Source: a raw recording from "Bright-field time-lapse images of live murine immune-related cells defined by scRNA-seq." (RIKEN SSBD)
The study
The depositors filmed single live mouse cells, isolated each with an automated cell picker, and profiled it by single-cell RNA sequencing, which gave its type. One set covers three cell lines (T cell, leukemia, hematopoietic progenitor); the other covers primary peripheral blood mononuclear cells (CD4+ T, CD8+ T and B cells).

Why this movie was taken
It is one of many in the blood cell set, pairing label-free images with a sequenced identity. The cell was typed as a primary CD4+ T cell. No treatment, stimulus or control is recorded; strain, medium, temperature and substrate are not given. Single panel, greyscale transmitted light, one focal plane, Nikon Ti2-E inverted microscope, 20x objective. There is no fluorescent marker: brightness is optical contrast and depends on focus. 30 frames, 1 min apart, 0 to 29 min. The field is a 32 x 32 µm crop, enlarged 4x from 100 x 100 pixels (0.08 µm per pixel as shown; original sampling 0.32 µm), with fixed contrast and no frames dropped or averaged. The crop appears to be re-centred on the cell in each frame (inferred), so travel cannot be read. It was not chosen for any event and may be uneventful.

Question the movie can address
What do the outline, size, internal texture and optical contrast of this cell do, if anything, over 29 min?

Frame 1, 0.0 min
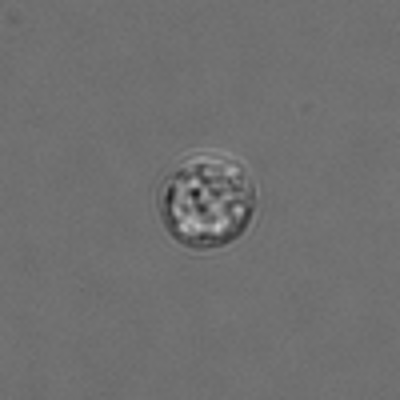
This is a single CD4+ T cell from mouse blood, a lymphocyte typed by its transcriptome. In resting cells of this kind, the nucleus fills most of the volume and is packed with clumped heterochromatin. The thin cytoplasmic shell holds a few mitochondria and an actin cortex under a membrane that is folded into microvilli in other preparations. In blood such cells stay round and metabolically quiet. Chemokine, integrin ligand or receptor engagement makes them polarise, extend a lamellipodium and trail a uropod. No stimulus is recorded here, so the movie asks how steady an isolated cell's shape and interior are over half an hour.

At the start the cell is round and unpolarised, about 7 to 7.5 µm across, as expected for a small, non-blasting lymphocyte. Its smooth, nearly circular edge shows no blebs, leading edge or tail, so cortical tension probably dominates and adhesion is weak. The mottled interior, with two compact dark spots near the middle, probably combines chromatin clumps or nucleoli with overlying organelles, but transmitted light cannot separate them, and focus sets which look dark. The intact outline and strong internal contrast fit a living cell, though one frame cannot prove viability.

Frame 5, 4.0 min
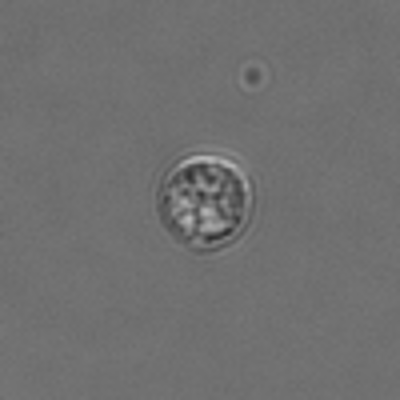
The T cell is not as still as its round outline at the start suggested: its cortex deforms slightly and recovers within a couple of minutes, while its interior pattern changes every minute. The edge becomes faintly peaked on one side at 2 min and more angular, with two blunt corners, at 3 min, then is round again at 4 min with little change in size. These may be small actin-driven ruffles or weak protrusions pulled back by cortical tension, but a ruffled cell turning in view could look similar. No front or tail persists, so this is not polarisation.

The two central dark spots cannot be followed from minute to minute, so they are not reliable landmarks for nucleoli or chromatin clumps. Chromatin seldom rearranges wholesale this fast. The cell is more likely turning on weak attachments, with organelle movement and small focus shifts contributing. It need not roll along the dish to do so: by estimate, thermal motion alone would turn a free sphere of this size by tens of degrees in a minute. The intact edge and persistent contrast show no sign of lysis.

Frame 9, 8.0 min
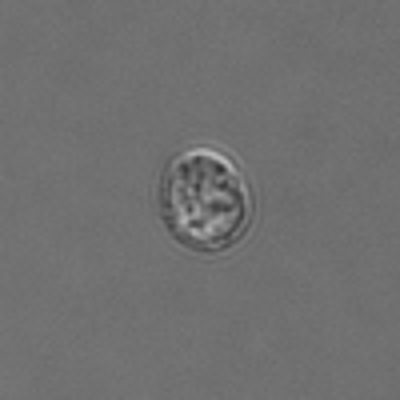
The T cell stays round for most of this interval, then becomes ovoid at its end, its largest departure from a sphere so far. It is close to circular at 5 and 6 min and has a blunt corner on one flank at 7 min. By 8 min it measures roughly 8.3 by 7 µm, with a smooth outline that narrows toward one end. Its projected area changes little, which argues against marked swelling or shrinkage. Cortical actomyosin may be squeezing the cell lengthwise, as in early lymphocyte polarisation, but a cell that was already slightly oval could also have turned to show its long axis. With no lamellipodium or uropod and only one elongated frame, polarisation is not established.

The interior still reorganises between minutes, which fits a turning cell but does not exclude organelle movement. At 8 min a dark band curves inward from one flank, possibly a nuclear fold or organelles beside the nucleus, but it has no clear counterpart at 7 min.

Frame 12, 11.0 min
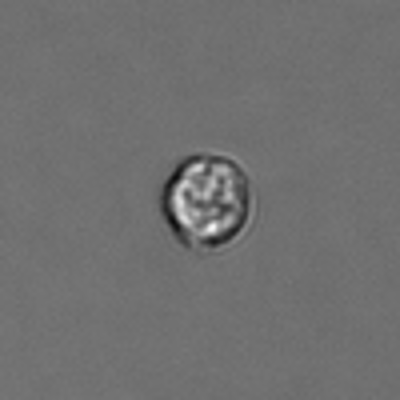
The T cell does not follow up its elongation at 8 min with polarisation. It rounds up again over the next minute, bulging into a blunt corner on one flank at 9 min, and by 10 min that corner is replaced by a small notch. Such brief, shifting deformations fit a soft cortex pulled back by actomyosin tension, or a slightly irregular cell turning; neither produces a stable front or tail.

At 11 min the cell gains a thick dark rim around a brighter interior, with no measurable change in projected size from 10 min. This abrupt change probably means that the cell sits at a different height relative to the focal plane, because a loosely attached cell moved or because the focus itself shifted, so neither volume loss nor chromatin condensation is indicated. The rim is interrupted at one point, with one edge jutting slightly outward. That may be a small membrane fold or protrusion, or an optical break; the retained internal contrast argues against rupture.

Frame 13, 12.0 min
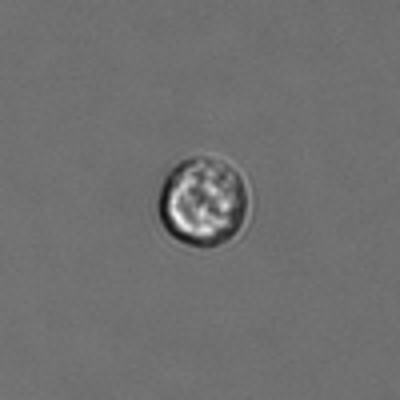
The T cell loses the interruption in its edge within a minute and is again enclosed by a continuous, nearly round outline, with no protrusion where one side had jutted out. A small membrane fold could have been drawn back by the actin cortex, or it could have turned out of view; an optical break that vanished with a slight change in height would look the same. The restored outline and strong internal contrast further weaken rupture as an explanation.

The cell stays about 7 by 7.5 µm, so there is no measurable volume change. The thick dark rim persists, suggesting that the cell remains near the height it reached at 11 min rather than having flickered through it. A bright crescent inside one flank also carries over, but the finer mottling is rearranged and cannot be matched spot for spot. Such a crescent can arise from refraction at a rounded edge, so its persistence does not rule out rolling. No front or tail has formed.

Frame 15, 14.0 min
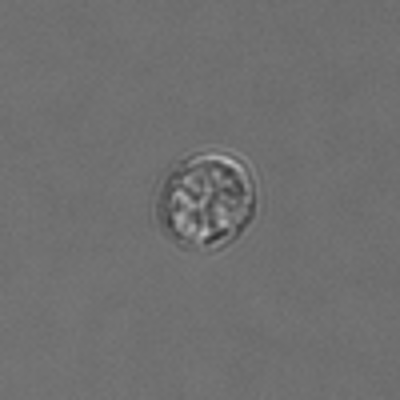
The T cell loses its thick dark rim over these two minutes, most likely because its height relative to focus has changed again, and one side of its edge changes most. At 13 min the rim weakens overall and breaks beside a small bright bump. By 14 min the edge is back to the thin, uneven look of the first ten minutes, and a broad bright arc caps that flank, ending in a slight step in the outline. Similar arcs lay on the same flank at 1, 4 and 8 min, so refraction at a rounded edge lit slightly from one side explains it better than a new bleb. The bump and step could still be a small membrane ruffle.

The cell measures about 7.5 µm across, as at 12 min, so its size does not change with the rim. Its interior shows dark patches separated by branching bright lines, consistent with chromatin clumps but not proof of them. A dark rod about 2 µm long lies just inside the edge opposite the arc, possibly a mitochondrion or a membrane fold. Neither lysis nor a front-and-tail axis is evident.

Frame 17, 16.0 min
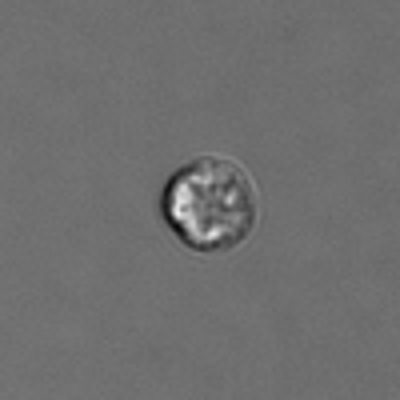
The T cell shows no sign that a bleb lay under the bright arc of 14 min: the arc shrinks to a pale segment by 15 min and a thin bright line by 16 min, and the flank neither bulges nor draws in. With the same flank brightened repeatedly in the first ten minutes, refraction at a tilted edge is the better reading. The dark rod is also gone by 15 min, so the mitochondrion or fold it may have been has moved, turned or left focus.

The opposite flank gains a dark rim that thickens over both minutes, lined by a bright crescent at 16 min, on about the same side as the crescent at 11 and 12 min. This lopsided contrast probably reflects uneven illumination combined with the changing height of the cell. An off-centre nucleus could contribute, but it cannot be identified here. The cell stays near 7.5 µm across and nearly round, apart from a slightly flattened side, so the asymmetry is not evidence of a front and tail.

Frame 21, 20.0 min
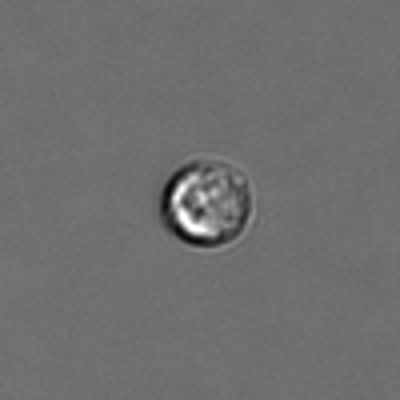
The T cell passes through another brief, shallow deformation and rounds up again, so its cortex still springs back without committing to a front or tail. It is slightly oval with a blunt corner at 17 min, and more angular at 18 min, about 7 by 7.5 µm with one flattened flank. By 19 min it is nearly circular, and it stays so at 20 min. Actomyosin tension could smooth out such a bulge within a minute, though an irregular cell rolling would look similar. The size barely changes, so nothing points to swelling or shrinkage.

The dark rim and bright crescent favour the same flank at 16, 17, 19 and 20 min, while the mottling inside is rearranged each minute. If the cell is rolling, an off-centre nucleus should shift with it, so this asymmetry more likely comes from refraction under uneven illumination. That weakens the nuclear explanation offered at 16 min. A faint bump outside the rim at 20 min may be a small membrane fold, but it appears in only one frame.

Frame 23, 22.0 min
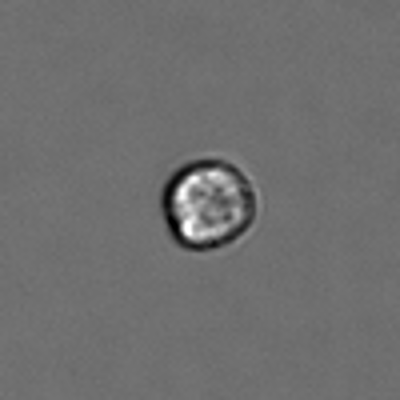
The T cell deforms shallowly again without polarising, while a change in its height relative to focus probably alters its contrast. At 21 min it is slightly oval, with a small notch on one flank and an uneven edge opposite. By 22 min the notch is gone, and the cell has a blunt corner beside a flattened side. Local actin protrusion or uneven cortical tension could produce this, but so could turning of an irregular cell. The bump at 20 min is lost at 21 min, so the later corner cannot be called its continuation.

The one-sided rim and crescent spread into a nearly complete dark rim with a bright inner ring. This ring need not mark the nuclear boundary, since refraction could create it. The cell stays about 7.5 to 7.7 µm across, and as at 11 min a thick rim brings no shrinkage. Nothing indicates lysis or sustained volume change.

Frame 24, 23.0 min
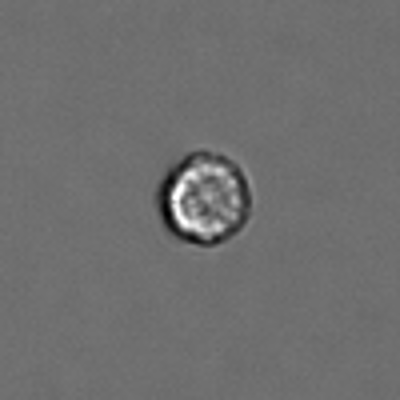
The T cell exchanges one shallow deformation for another within a minute, as it has done repeatedly, and still forms no front or tail. The blunt corner and flattened side of 22 min are gone. A low bulge about 2 µm wide now lifts the rim on a different part of the edge, with a slight nick beside it and a greyish gap between the rim and the bright inner ring. This could be a small bleb or actin ruffle filled with organelle-poor cytoplasm, but an existing membrane fold rolled into profile would look the same, and it has only one frame behind it.

The bright crescent is again continuous along the flank it favoured from 16 to 20 min, while the mottling inside is rearranged. Its return to that side despite the changed interior further supports refraction over an off-centre nucleus. The cell stays about 7.5 µm across with strong internal contrast, so nothing suggests swelling or lysis.

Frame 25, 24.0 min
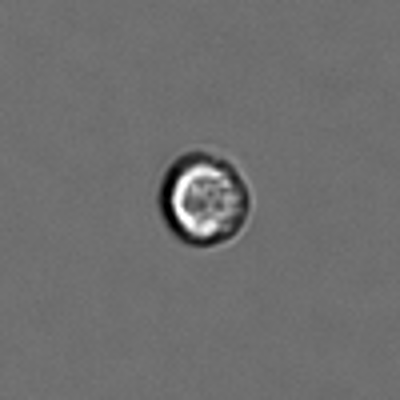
The T cell keeps the low bulge seen at 23 min for at least another minute: the outline still rises beside the nick, which is at nearly the same place and a little deeper. If these are the same features, a membrane fold or small ruffle and its crease stayed in view, which argues against a large roll over this step. The greyish gap inside the bulge has disappeared because the dark rim thickened there, probably through altered focus, so the bulge looks less distinct without having been drawn in.

The rim and crescent strengthen along their favoured flank, while the opposite side dims and its mottling runs almost to the edge. A change in height or tilt probably explains this better than cytoplasm or nucleus moving to one side. Fine streaks on the dimmer side could be shallow membrane folds or optical fringes. At about 7.2 by 7.7 µm, the cell is essentially unchanged in size, so the thicker rim does not indicate shrinkage, and no front or tail forms.

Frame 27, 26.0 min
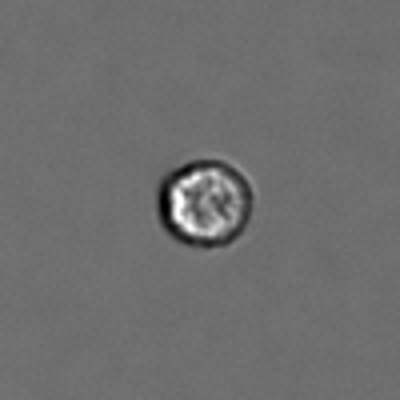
The T cell loses both the low bulge and the nick of 23 and 24 min and is almost circular by 25 min. At 26 min it is slightly oval, with one shallowly flattened side. The fold and its crease could have been smoothed out by cortical tension, or could have turned out of view. The long axis now lies roughly across that of 24 min, but the cell still measures about 7.5 by 7.1 µm. This difference is close to the measurement limit, so it shows no clear squeezing or volume change, and no front or tail forms.

The streaks on the dimmer side vanish by 25 min as the rim evens out, which makes lasting membrane folds there unlikely. The bright crescent shortens, then looks scalloped, but keeps to its usual flank while the mottling inside is rearranged. An oblique dark bar at 26 min could be a chromatin clump, a nuclear fold or organelles; with no clear counterpart at 25 min, it cannot be assigned. Turning with a small change in height relative to focus still fits, though organelle movement cannot be excluded.

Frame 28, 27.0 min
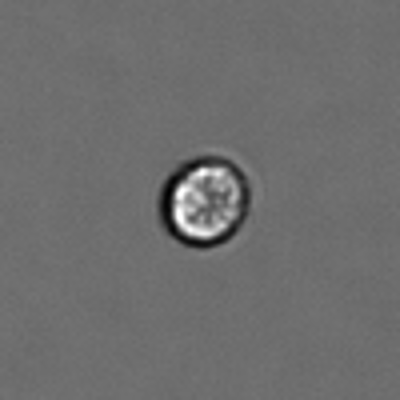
The T cell becomes slightly more oval within a minute but still does not polarise: both ends stay blunt, without a lamellipodium or uropod. It measures roughly 7.7 by 6.9 µm, and its long axis now runs obliquely, parallel to the shallowly flattened flank seen at 26 min. That flattening appears to persist in nearly the same place, so uneven cortical tension may be holding it, or the cell may have turned only a little. The elongation is weaker than at 8 min, and the projected area is essentially unchanged, so neither squeezing nor volume loss is established.

The oblique dark bar is gone, replaced by dark spokes meeting near the middle with bright gaps between them. Clumped lymphocyte chromatin can look like this, but overlying organelles and focus could too, and wholesale chromatin rearrangement within a minute is unlikely. The rim thickens and the crescent smooths on its usual flank, favouring a height or tilt change. The intact edge gives no sign of lysis.

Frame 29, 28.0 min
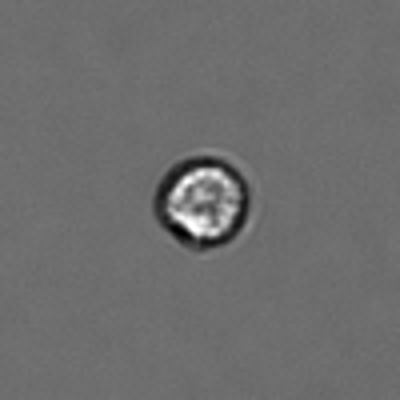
The T cell rounds up from its oval shape within a minute, but its cortex flattens at one blunt end of the former long axis. The flank that had stayed flat at 26 and 27 min is curved again, so any uneven tension holding it there was short-lived, or the cell has turned. The new flat stretch carries an unusually dark patch, and beside it a grey lip under 1 µm high juts past a small break in the rim. A membrane fold or small bleb, with the cortex drawn in next to it, could produce this pairing, but so could an irregular edge rolled into profile or refraction at a tilted surface. It resembles the interrupted edge at 11 min, which was gone a minute later.

The spokes are replaced by separate dark patches, so they were not a stable chromatin pattern in view. The cell measures about 7.5 µm across, without clear swelling, and its strong internal contrast argues against rupture. One local lip does not make a front or tail.

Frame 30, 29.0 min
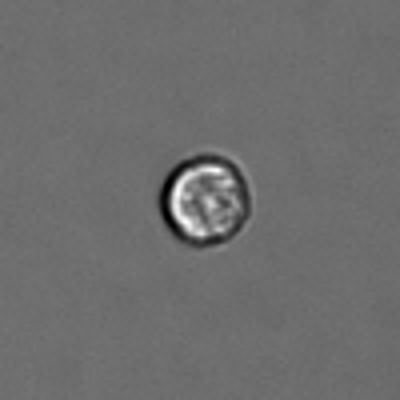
The T cell loses both the lip and the flattened, dark-patched stretch seen at 28 min, ending the movie nearly round, about 7.5 µm across and without a front or tail. Its cortex may have drawn back a small bleb or fold within the minute, but an irregular edge turning out of view would look the same. A blunt corner now sits on another flank, with a slight dent in the rim nearby; neither can be traced to the lost lip. The mottling is rearranged again, while the smooth bright crescent returns to its usual flank, as expected if refraction sets it.

Over 29 min, the cell shows brief, shallow deformations but no sustained polarisation, swelling or lysis. This fits a quiescent lymphocyte held round by cortical tension and loosely attached, probably turning. Its rim has gone from thin and uneven in the first ten minutes to thick throughout the last ten, most likely a gradual shift relative to focus and not a change in the cell. The movie cannot separate active ruffling from turning, or show whether chromatin moved, and a maintained outline supports but does not prove viability.

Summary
This CD4+ T cell behaved like a quiescent lymphocyte: cortical actomyosin tension probably kept it round and pulled small distortions back, and it seemed only weakly attached. It began nearly circular, about 7 to 7.5 µm across, and ended much the same; naive human T cells average about 209 µm³, or 7.4 µm across if spherical (PMC10225623). In between, its edge formed blunt corners, flat stretches and small notches that mostly lasted a minute or two. It became angular at 3 min and ovoid at 8 min (about 8.3 by 7 µm, its strongest elongation), had an interrupted rim with a slight projection at 11 min, a low bulge at 23 and 24 min, was mildly oval at 27 min, and had a small lip at 28 min. None became a lasting lamellipodium or uropod. The tension (about 150 pN/µm) and viscosity (about 870 Pa s) reported in that study would round such a cell in roughly 20 s by estimate, so recovery within a minute needs no special response. The mottled interior, presumably nucleus plus overlying organelles, changed every minute, too fast for wholesale chromatin rearrangement. Turning of the cell, organelle movement and small height changes are likelier.

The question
The movie answers this partly. The outline is answered best: the cell stays near-round with brief, shallow deformations (3, 8, 11, 23 to 24, 27 and 28 min) and no sustained polarisation. Projected size stays near 7 to 7.7 µm, with no trend that holds however the rim is read, and thick rims bring no shrinkage; volume cannot be measured. Texture changes throughout, as 0, 12, 20, 26 and 29 min show, but its cause is unresolved. Contrast does progress, in steps: the rim is thin and uneven from 0 to 10 min, thick at 11 and 12 min, thin again at 14 min, and thick throughout the last ten minutes. A gradual change in height relative to focus, of cell or stage, probably explains this. Active ruffling and turning cannot be separated.

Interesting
1. The cell's interior loses recognisable landmarks within a minute while its outline barely changes. Relative to marks fixed in the optics, the cell also shifts about 260 µm in all, in nearly one direction. Other cells filmed in this set shift the same way by different amounts, so drift of stage or liquid is likelier than crawling. Rolling along the dish is not needed for the texture change: another CD4+ T cell that hardly shifted for ten minutes changed its texture just as fast. Thermal turning of a loosely held sphere, by estimate tens of degrees a minute, or organelle movement would do; I moderately favour turning. A nuclear dye, a mitochondrial dye and a few membrane-bound beads, imaged every few seconds in three dimensions, would separate them.

2. The cell forms small edge features (11, 23 to 24 and 28 min) that flatten or vanish within a minute or two. They could be blebs, ruffles or permanent folds passing through profile. The bulge and nick at 23 and 24 min stayed in place between two frames, which argues against a large roll then. Confidence that any is active is low. Fast imaging of membrane and F-actin, with latrunculin or myosin inhibition, would test this.

3. The lopsided contrast is present from the start: a bright arc on one flank when the rim is thin, and a dark rim with an inner crescent on roughly the opposite flank when it is thick, from 11 min onward. Its direction swings slowly by about 50° while the interior changes every minute, and most other cells in the set also keep their own steady bias. Uneven illumination is therefore likely, and an off-centre nucleus much less so. Rotating the illumination, stepping focus and adding a nuclear dye would decide; fixed-focus beads would show whether the rim changes come from stage drift or the cell's height.

